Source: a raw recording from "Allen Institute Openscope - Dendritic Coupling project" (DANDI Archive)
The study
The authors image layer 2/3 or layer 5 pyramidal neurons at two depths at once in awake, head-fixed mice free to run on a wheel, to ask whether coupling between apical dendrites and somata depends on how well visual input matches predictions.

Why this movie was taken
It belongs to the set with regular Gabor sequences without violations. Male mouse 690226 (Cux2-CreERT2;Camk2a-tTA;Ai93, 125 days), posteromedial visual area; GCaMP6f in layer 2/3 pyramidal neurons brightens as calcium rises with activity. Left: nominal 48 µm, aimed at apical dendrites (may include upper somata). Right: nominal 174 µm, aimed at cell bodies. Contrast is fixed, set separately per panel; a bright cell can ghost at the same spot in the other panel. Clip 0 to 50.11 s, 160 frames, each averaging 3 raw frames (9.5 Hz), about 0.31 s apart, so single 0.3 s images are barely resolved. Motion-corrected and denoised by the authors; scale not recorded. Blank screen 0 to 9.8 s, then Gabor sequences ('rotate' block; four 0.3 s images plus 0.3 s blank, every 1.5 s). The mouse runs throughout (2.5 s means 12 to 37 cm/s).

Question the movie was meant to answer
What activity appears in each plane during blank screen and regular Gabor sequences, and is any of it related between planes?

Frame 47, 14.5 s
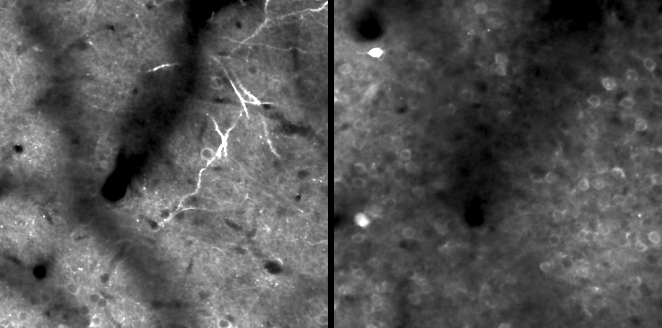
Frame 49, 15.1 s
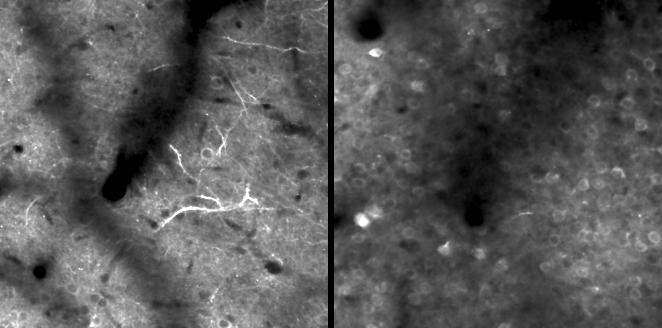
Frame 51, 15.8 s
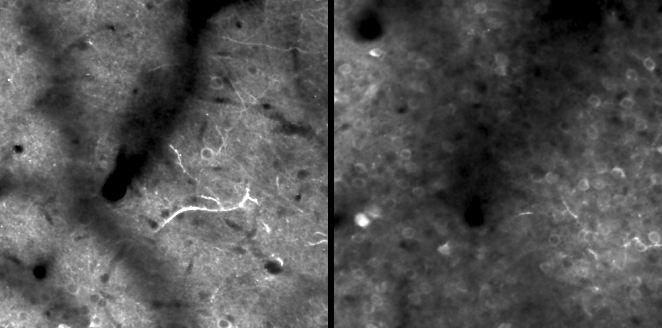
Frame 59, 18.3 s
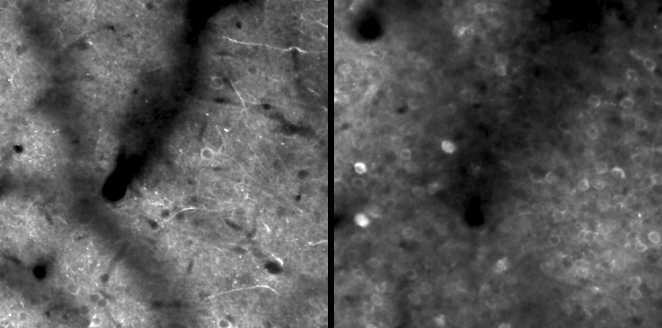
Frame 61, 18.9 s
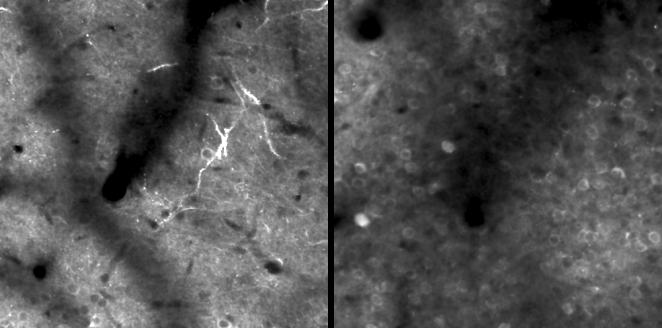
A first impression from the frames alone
Two shallow subtrees converge on one point but activate separately and in turn. Seen: the broad set peaks at 14.5 s and its lower stretch runs down to a point beside the large vessel. At 15.1 s the thick branched dendrite, which starts at nearly the same point, is intense while the first set fades. The second fires again at 17.0 s, mostly without the first, and the first at 18.9 s with the second only faint. Inference: two neighbouring neurons would explain this simply. If the convergence is a true branch point, one neuron is activating different apical subtrees about 0.6 s apart, which would be strong branch-level compartmentalisation and bear directly on the study's coupling question. Whole-tuft transients are more usual in other work, so a split tuft would be notable.

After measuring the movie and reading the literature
Overlapping dendrites firing apart, probably two neurons
Two branched dendrites that seem to meet near a blood vessel did light up at different times in this recording, but they lie slightly side by side rather than clearly merging, so two neighbouring neurons are more likely than one neuron using its branches separately, although no image stack exists here to prove it.

What is missing comes first: only a structural stack could show whether these two dendrites share a trunk, and none is available. The two later recordings of the same field do not bring the overlap into focus.

The firing pattern itself is real. The broad set (A) lit up at frame 47 with the thick dendrite (B) at baseline; B rose from frame 48, peaked at frame 50 as A faded, fired again at frame 55 without A, and was near baseline when A fired at frame 61. In this clip all four A peaks found B at baseline. Segments within each set mostly correlate above 0.9, and the two sets at about 0.07. Lateral motion was at most 0.1 px.

One neuron with a split tuft is not supported. Along the overlap A's line lies 1.3 to 2.3 px from B's (four A against four B events), and B's inner trunk stays dark in four of four A events. Two neighbouring neurons explain this simply, at about 85%.

Several measurements are weaker than I first took them to be. The gap narrows toward the lower-left end, near the resolution limit. The diffuse light beside the vessel, a possible root for A, is strong in one of four A events and partly present in two of four B events. The deep haze there is not specific to A. B's trunk beyond the overlap is bright in one of four B events. A's lower stretch does not taper steadily.

In the same mouse 17-18 days later, both trees are recognisable. A again usually fires without B, giving 13 of 15 A peaks over three recordings. But in rec_15985523 both B events overlapped A activity, so the separation is not absolute. Over all recordings 3 of 7 B peaks fell within about a second of an A peak; chance gives this 13% of the time, the order varies, and seven events give little power. Two somata that brightened with B here did not do so later.

The frames are motion-corrected, denoised by the authors, averaged in threes and shrunk. Averaging blurs onsets below 0.3 s and shrinking limits the measured gap, but neither would create separate events 0.9 s or more apart. Seeing a single plane is what makes the two processes seem to meet. What the denoising did to small signals is untested.

Neither the dataset record nor any paper found describes this pair. The nearest opened paper, on traced layer 5 tufts, reports sibling branches correlated at 0.92 and names overlap with other neurons as a source of false local signals. What remains is one untraced example, useful as a caution: a region drawn on the overlap would mix both time courses.

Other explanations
1. One neuron with two apical subtrees firing separately (about 12%). For: they look joined in single frames; the offset narrows toward the end; B overlapped A in 2 of 2 B events in rec_15985523; 3 of 7 B peaks lie within 3 frames (0.95 s) of an A peak. Against: that closeness is not beyond circular-shift chance at any window (within 1, 2, 3, 5 frames: 2, 2, 3, 3 of 7; P 0.12, 0.29, 0.13, 0.41), the order varies (A first in the main clip, B first in the later movie), and B's inner trunk stays dark in 4 of 4 A events. With only 7 B events the test has little power.
2. Interplane ghosting (about 1%). Deep copies at the same coordinates are faint, and both sharp processes are brightest in the shallow panel, so the deep panel does not supply them.
3. Motion or focus shift (about 1%). Lateral motion <=0.1 px in the event frames; axial shift was not measured, but B appears and disappears while static structure stays registered.
4. Other, including denoising or averaging effects (about 1%).
Not a rival but rejected: deep somata near (111,250) and (145,252) as B's parent, r 0.62 each in the main clip, not reproduced at B events later.

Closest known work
Nearest: PMC6974354 (passages opened): sparsely labelled, reconstructed V1 layer 5 tufts; sibling branches r = 0.92, branch-specific events rare and small; overlapping dendrites of other neurons are named as a source of false local signals and were excluded. Same: the overlap problem and the high within-tree correlation. Differs: layer 5, V1, neurons traced. Left as new: nothing beyond one untraced example in PM layer 2/3.
PMC10192216 (passages opened): same mouse line and Gabor task; segments 'often intersect with one another', and many regions 'likely include' independently active segments of the same neurons. Differs: one plane per mouse, primary visual cortex, population statistics.
PMC6821494 (passages opened): traced L2/3 and L5 motor cortex neurons; most dendritic transients coincide with global events, independent events rarer in L2/3; includes an L2/3 branch that stays active after a multi-branch event.
PMC8979587 (passages opened): backpropagating spikes fail to evoke calcium in some L2/3 branches but not in sister branches, a possible mechanism for rival 1.
PMC10860604 (passages opened): somata and dendrites not from the same neurons.

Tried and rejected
Deep somata as B's parents: r 0.62 each in the main clip, not reproduced in later sessions. Soma at (42,51), bright at frame 47: r 0.21 with A. A-then-B sequence: circular-shift P 0.61 in the main clip and 0.07 in rec_15985523 at 3 frames, 0.12-0.41 pooled over four windows. Taper of A as proof of a distal end: flat at 2.1-2.75 px, dropped. Root glow: called decisive in my first draft, now weak (strong in 1 of 4 A events, present in 2 of 4 B events). B's continuing trunk: bright in 1 of 4 B events only, dropped as proof. Later movies used as a stack: overlap too faint. First script failed on an import.

